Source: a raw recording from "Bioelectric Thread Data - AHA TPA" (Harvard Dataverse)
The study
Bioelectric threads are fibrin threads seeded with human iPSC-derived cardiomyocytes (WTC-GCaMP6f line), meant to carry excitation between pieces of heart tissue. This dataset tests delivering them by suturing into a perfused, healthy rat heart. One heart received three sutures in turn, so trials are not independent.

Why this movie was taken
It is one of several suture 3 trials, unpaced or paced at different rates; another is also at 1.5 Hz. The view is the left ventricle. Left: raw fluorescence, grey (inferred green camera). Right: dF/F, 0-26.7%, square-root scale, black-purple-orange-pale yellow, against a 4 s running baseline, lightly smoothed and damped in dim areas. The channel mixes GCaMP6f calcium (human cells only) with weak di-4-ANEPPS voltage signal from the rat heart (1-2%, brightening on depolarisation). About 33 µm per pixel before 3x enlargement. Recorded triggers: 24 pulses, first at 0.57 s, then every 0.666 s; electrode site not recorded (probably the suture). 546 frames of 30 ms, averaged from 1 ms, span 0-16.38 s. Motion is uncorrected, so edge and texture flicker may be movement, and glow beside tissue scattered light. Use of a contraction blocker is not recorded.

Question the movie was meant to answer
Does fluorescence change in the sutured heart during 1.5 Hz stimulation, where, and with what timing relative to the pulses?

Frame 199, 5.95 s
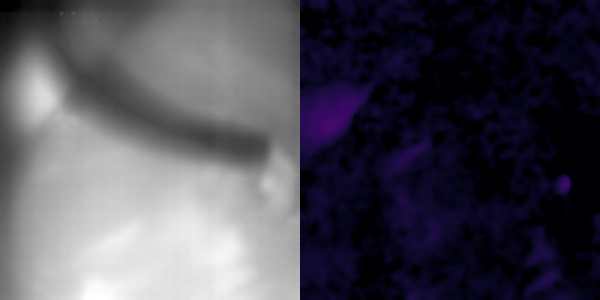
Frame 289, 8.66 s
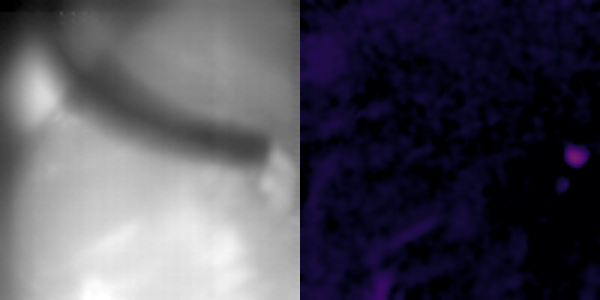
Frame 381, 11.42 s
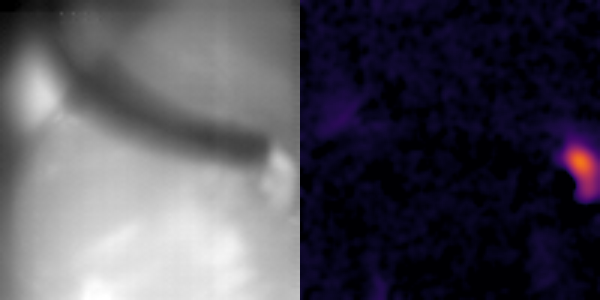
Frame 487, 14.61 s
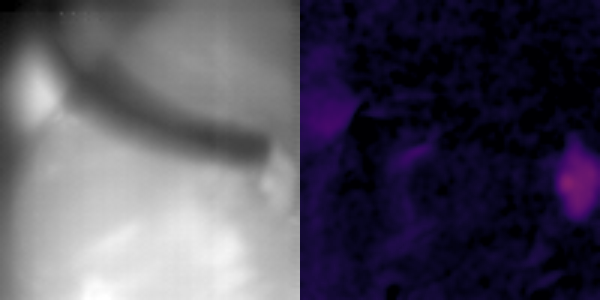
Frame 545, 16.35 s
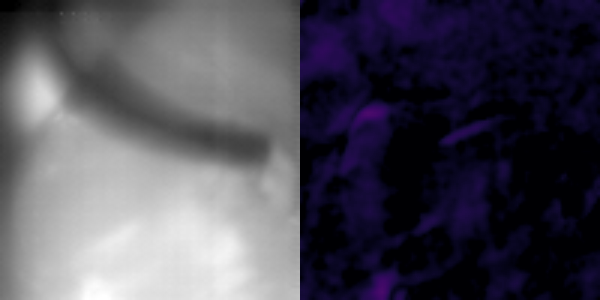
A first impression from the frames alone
Stable 1:1 response gives way to a 4:3-like pattern, and delay alone does not predict failure. Seen: the kymograph shows 20 regular transients, a gap at the pulse due at 13.22 s, three responses, then no response to the pulse due at 15.89 s. Measured in my notes: steepest-rise delay is steady at about 0.12 s, reaches about 0.17 s near 11.4 s without failure, then falls to about 0.14 s before the first miss. After the pause it lengthens 0.11, 0.12, 0.14 s and fails again. Both misses therefore follow a delay near 0.14 s, while a longer delay of 0.17 s was followed by a response. Known: classical Wenckebach block fails after the longest delay of a run. Only the second miss has that form. Inference: two processes may be acting, one setting conduction delay and another setting capture (marginal stimulus, drifting threshold, electrode contact). Frame timing and only two misses limit confidence.

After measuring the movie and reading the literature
Skipped beats in a sutured human-cell thread
Human heart cells on a thread sewn into one rat heart answered nearly every pacing pulse at 1.5 per second but skipped four in two recordings; two of the four skips came after the slowest answer of their run and two did not, so delay is only a partial warning.

The exposed patch of human cardiomyocytes follows the stimulator, not the rat heart. The rat beats at about 3 Hz in all three paced recordings, nearly twice 1.5 Hz, so this movie alone could mislead. At 2 Hz the patch follows pulses while rat phase varies, and rat beats during pauses evoke nothing.

The pixel observation holds for this movie. Of 24 pulses, 22 are answered. Delay to half-rise is near 192 ms by pulse 10, climbs to 235 ms at pulse 17 and falls to 207 ms at pulse 19; pulse 20 then fails. The next delays are 168, 187 and 207 ms before the second failure. Binning adds under a millisecond of typical error. '4:3' is one group, cut off by the end of the recording.

The general claim is weaker. Across both 1.5 Hz trials, two of four misses follow the longest delay of their run. A third follows 194 ms when only one earlier delay was longer, by 4 ms. Only pulse 20 here is a strong exception. At 2 Hz the patch shows 3:2, 2:1 and one 4:3. All of this is one heart.

Where it fails is partly inferred. At the two misses tested, no visible region responded above about 2% of a transient. During the pulse 17 excursion the whole patch shifted together. But at 2 Hz, transit across the patch also lengthened, in seven of seven second responses, so slowing is not only upstream. The patch answered at recovery times of 0.29-0.33 s at 2 Hz yet was silent at 0.45-0.47 s here; unless stimulus strength differed, its own refractoriness is an unlikely cause. I infer a weak link out of view, at the electrode contact or in the hidden thread, with a recovery element. Graded stimulus strength would separate these and was not recorded.

Flat delays before block and a shorter one afterwards are recognised as atypical Wenckebach in the nearest paper opened (PMC11390567). Failure without the longest delay therefore does not require a second process.

A slow apparent knot shift recurs every 8.14-8.17 s in the paced movies, with similar cycles in unpaced views. Three of four misses come soon after a reset, but tests free of a chosen window do not support the link (p 0.33 and 0.07). It is a nuisance variable to record, not a shown cause.

No source paper was found and the record mentions no missed pulses. What remains new is the setting. The practical message is that, in this preparation, 1.5 Hz pacing is close to the rate at which 1:1 response fails.

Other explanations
Simple deterministic Wenckebach: about 12%. For: 2 of 4 misses follow the longest delay; a third nearly flat. Against: delay falls for two beats before 024 pulse 20.
Pure capture failure at the electrode (threshold or contact), no recovery element: about 20%. For: all-or-none loss, common latency excursion in 024. Against: ordered 3:2 and 2:1 and post-pause shortening. Near-threshold latency with recovery would mimic the preferred account.
Refractoriness of the visible patch alone: about 5%. Against: answered at 0.288-0.330 s at 2 Hz yet silent at 0.447-0.472 s at 1.5 Hz. Caveats: strength may differ between trials, and 2 Hz failures overlap the answered intervals.
Rat heart drives the graft: under 2%. Rat period 0.3313-0.3323 s in 3 of 3 paced movies, so 1.5 Hz alone is ambiguous; at 2 Hz the graft follows pulses at varying rat phase, and rat beats in pauses evoke nothing.
Pulses not delivered: about 3%; the trigger is recorded, current is not.
Projection, averaging or excerpting: under 2%. Measurements used the raw panel, not dF/F. Binning contributes about 0.6 ms against 15-45 ms excursions; 8-bit video and gamma cannot remove a transient; whole recording used. The patch is cut by the field edge, so earlier activation may be out of view.

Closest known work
Nearest: PMC11390567 (opened, passages). Atypical Wenckebach may show several constant PR intervals before block and a shorter interval on the first conducted beat afterwards. Same: flat delays, miss, shorter first delay in 025. Differs: AV node of patients. Left as new: only the setting, a freshly sutured human cardiomyocyte thread.
PMC9319595 (opened, passages): stimulus-to-response time lengthened progressively on going from 60 to 90 bpm, but was constant from another lead position. Same: delay depends on rate and site. Differs: human AV/His region.
PMC7192127 (opened, passages): capture lost through lead displacement or inadequate output margin. Same: marginal capture. Differs: clinical, no beat-resolved delay.
PMC4498815 (opened, passages): human grafts in rat hearts with GCaMP3; injected grafts followed host pacing to 5-6.5 Hz, epicardial patches were uncoupled. Same: human graft, rat heart, maximum capture rate. Differs: 4 weeks after implantation; no beat-by-beat failure pattern in the passages read.
PMC4585316, PMC7523067, PMC11632264, PMC4935945: abstracts only, not opened.

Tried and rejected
Rat-driven 2:1 capture: rejected. Graded response at 2 misses: none above about 2% of a transient. Slowing within the patch as the source of the 024 excursion: rejected, but found at 2 Hz and after the pause. Mechanical cycle as proven trigger: rejected by window-free tests; pulse-level Fisher p 0.006 (3 of 6 pulses within 0.8 s of a reset missed, 1 of 37 otherwise) discounted because the window is post hoc and pulses are not independent. Suture motion versus delay: no correlation (Spearman 0.15 and 0.25 in 024; 0.35 and 0.04 in 025); knot y -0.61 and -0.46, drift-confounded. Apparent knot shift could include shading or fluid refraction. Rat spike amplitude near 13.22 s: no obvious change. The first motion script failed and was replaced by least squares. A check lists 025 pulse 24 as missed only because the recording ends; it was answered.

